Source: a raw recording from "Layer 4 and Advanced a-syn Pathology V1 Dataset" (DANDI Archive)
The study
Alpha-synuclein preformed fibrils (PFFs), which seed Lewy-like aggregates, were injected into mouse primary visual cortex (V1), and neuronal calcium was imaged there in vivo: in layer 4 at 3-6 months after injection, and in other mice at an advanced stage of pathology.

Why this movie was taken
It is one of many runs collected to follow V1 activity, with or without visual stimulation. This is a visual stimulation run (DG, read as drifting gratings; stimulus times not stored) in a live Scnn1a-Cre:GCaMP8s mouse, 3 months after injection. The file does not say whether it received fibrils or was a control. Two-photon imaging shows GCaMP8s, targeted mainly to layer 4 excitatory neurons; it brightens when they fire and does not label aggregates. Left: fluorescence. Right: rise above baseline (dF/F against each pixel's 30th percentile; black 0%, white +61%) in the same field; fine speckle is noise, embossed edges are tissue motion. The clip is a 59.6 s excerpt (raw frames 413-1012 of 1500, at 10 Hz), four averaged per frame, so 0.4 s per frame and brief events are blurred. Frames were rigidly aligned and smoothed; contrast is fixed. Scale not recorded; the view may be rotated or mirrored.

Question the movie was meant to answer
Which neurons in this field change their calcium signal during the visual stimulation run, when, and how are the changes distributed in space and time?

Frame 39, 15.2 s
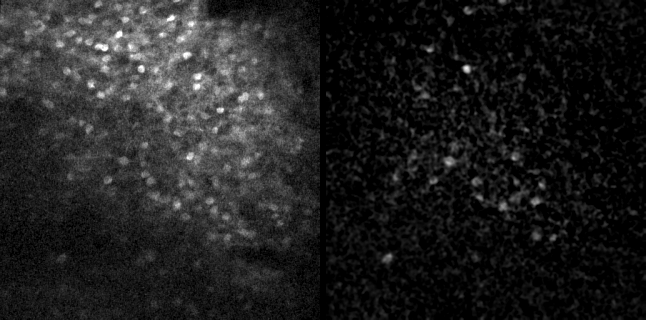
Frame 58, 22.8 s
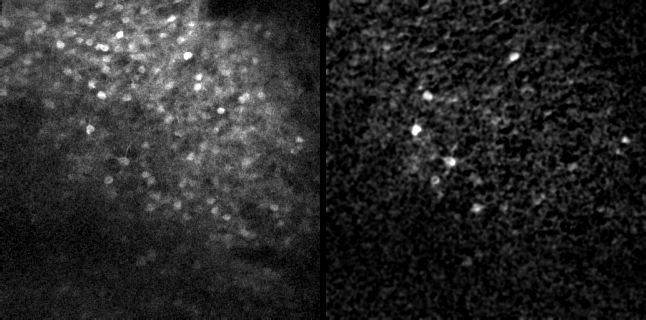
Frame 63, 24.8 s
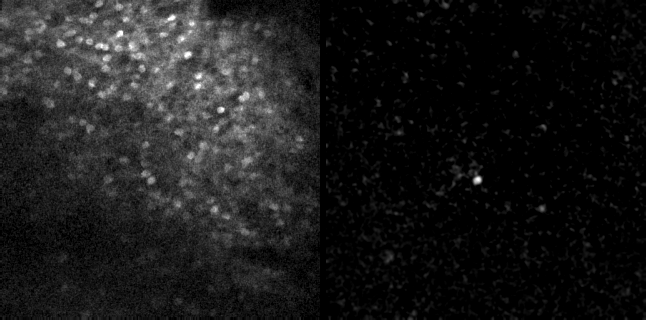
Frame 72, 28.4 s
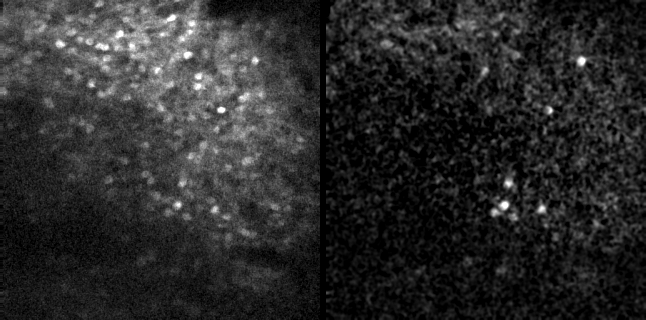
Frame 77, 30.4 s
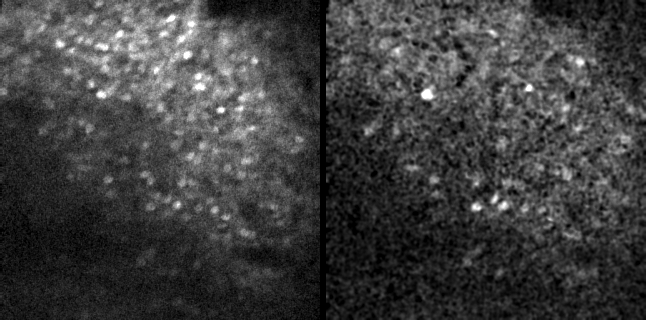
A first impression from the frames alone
A trough-phase neuron appears to change from firing every third cycle to firing almost every cycle. This neuron fired at about 12.4, 24.4 and 36.4 s, 12 s apart. It then rose at 44.0 and 48.4 s and again at 52.4 s, with a faint rise at the same site at 56.0 s, so it was active on nearly every 4 s trough late in the clip. The 52.4 and 56.0 s rises are matched here by position in the contact sheets and are not in the notes. Firing in the trough of the pooled signal suggests an off response, a delayed response or release from inhibition (inference). The change in recurrence could reflect stimulus order, adaptation, altered state or plasticity.

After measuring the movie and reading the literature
One neuron fires in the stimulus lull
In one minute of recording, all six detected rises of one visual-cortex neuron began when its neighbours as a group were least active, but the claim that it changed from every third to almost every cycle is no stronger than chance would give.

The claim's decisive tests cannot be run: stimulus times and identities are absent, and only 60 of 150 s is available. Of those that can, the test for a change came out against it.

The neuron is real and separate, the lower of two touching cell bodies at the edge of the bright region. With neuropil subtracted it rises at 12, 24, 36, 44, 48 and, weakly, 52 s, reaching 0.34-0.84 against noise of 0.075. A fit separating it from its partner keeps the first five. The claimed rise at 56 s is not an event. Smaller bumps at other phases exist.

All five clean events, six of six at a lower threshold, start on one step of a 4 s cycle, near the minimum of the pooled signal. That minimum lies at a similar frame count in 4 of 4 grating runs and is nearly absent in the spontaneous run, so it is probably the stimulus clock (inference). Allowing for 99 cells, uniform phases would give some cell this regularity 3.7% of the time. But such trough-phase cells are no excess in any movie (3 of 99 here, 5.7 expected), and in a second run of the same field the pre-set phase test failed (p = 0.98), though 4 of 5 low-threshold rises lie at or one step after the same phase. The preference is thus seen in one clip and only suggested beyond it.

The change from every third to almost every cycle is not supported. The event at 48 s continues the 12 s series; only 44 and 52 s are extra, and 40 and 56 s are empty. Random placement of six events gives a run of three 43% of the time and three in the last four cycles 14%. A late increase this large occurs in 32 of 99 cells, and the second run shows none. The 12 s series itself is borderline (5.1% for five events).

Processing matters. Four raw frames are averaged, and ten averaged frames make exactly one cycle, so 'same step' means only within 0.4 s. The 60 s excerpt shows 15 cycles, enough to create an apparent trend. Neither projection nor motion made the events: they are in raw fluorescence.

Best explanation: a sparse, probably selective layer 4 cell whose active cycles depend on grating and state (untested). Stimulus start and stimulus end cannot be told apart. Late and off responses in mouse V1 are known (nearest paper opened: PMC4537103). Nothing links this cell to fibrils: treatment is unknown. The source paper was not found. What is left as new is one cell's timing in one clip.

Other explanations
(1) Stimulus-onset or early-temporal-phase response (about 40%): for, it jumps just before the pool rises; against, about 1 s lead is long. Untested: no onset times.
(2) Off, delayed or rebound response (about 35%): for, the pool falls during the preceding 1 s; against, latency would be about 1.2 s and most cycles are skipped. Untested: no offset times.
(3) Arousal, locomotion or eye movement (about 20%): for, co-active partner in some events and long silent spells; against, common phase in this clip. No behaviour record.
(4) Plasticity or adaptation (about 5%): for, three successive events at 44, 48, 52 s; against, chance rates, silence at 56 s, no late increase in DG01.
(5) Steady 12 s recurrence: 4 of 5 clean events fit (chance 5.1%), but the population shows no three-cycle repeat (r = -0.11). If real, it argues against a change.
(6) Neighbour bleed, neuropil or motion: rejected for the five main events; 36 and 44 s involve both cells, seen as two separate peaks.

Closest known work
Nearest: PMC4537103 (passages opened): in awake mouse V1 a brief grating flash evokes early activation and an orientation-selective late reactivation lasting about 2 s; it also mentions a well-known OFF response. Same: V1 firing can come late after a stimulus. Differs: flashes with known times, and no evident late field potential for flashes over 200 ms. 
PMC6971207 (passages opened): layer 4 calcium responses to a familiar grating fall and adapt within a session; opposite direction, different stimulus.
PMC7092962 (passages opened): about 90% of mouse layer 4 neurons respond to drifting gratings, with orientation selectivity; no off-phase cell seen in the passages read.
PMC8643497 (passages opened): layer 2/3 somatosensory hyperactivity 9 months after striatal fibrils; different area, layer and measure.
PMC9481246 (abstract only): behavioural variability can look like response change; a lead only.
Left as new: only one cell's phase in one clip, with no excess of such cells.

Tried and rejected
First traces at a wrong pixel (row 191, column 151) showed nothing and were discarded. Motion, neuropil and neighbour bleed rejected as cause. A 12 s population sequence and an equal stimulus order in both runs found no support. A special class of trough-phase cells was rejected: no DG movie exceeds the uniform-phase expectation. Phase in DG01 is inconclusive: R 0.33 at the standard threshold; rises at 9.2, 13.6, 45.2, 49.2 s near the main phase, 31.2 s and a second rise near 15.2 s not.

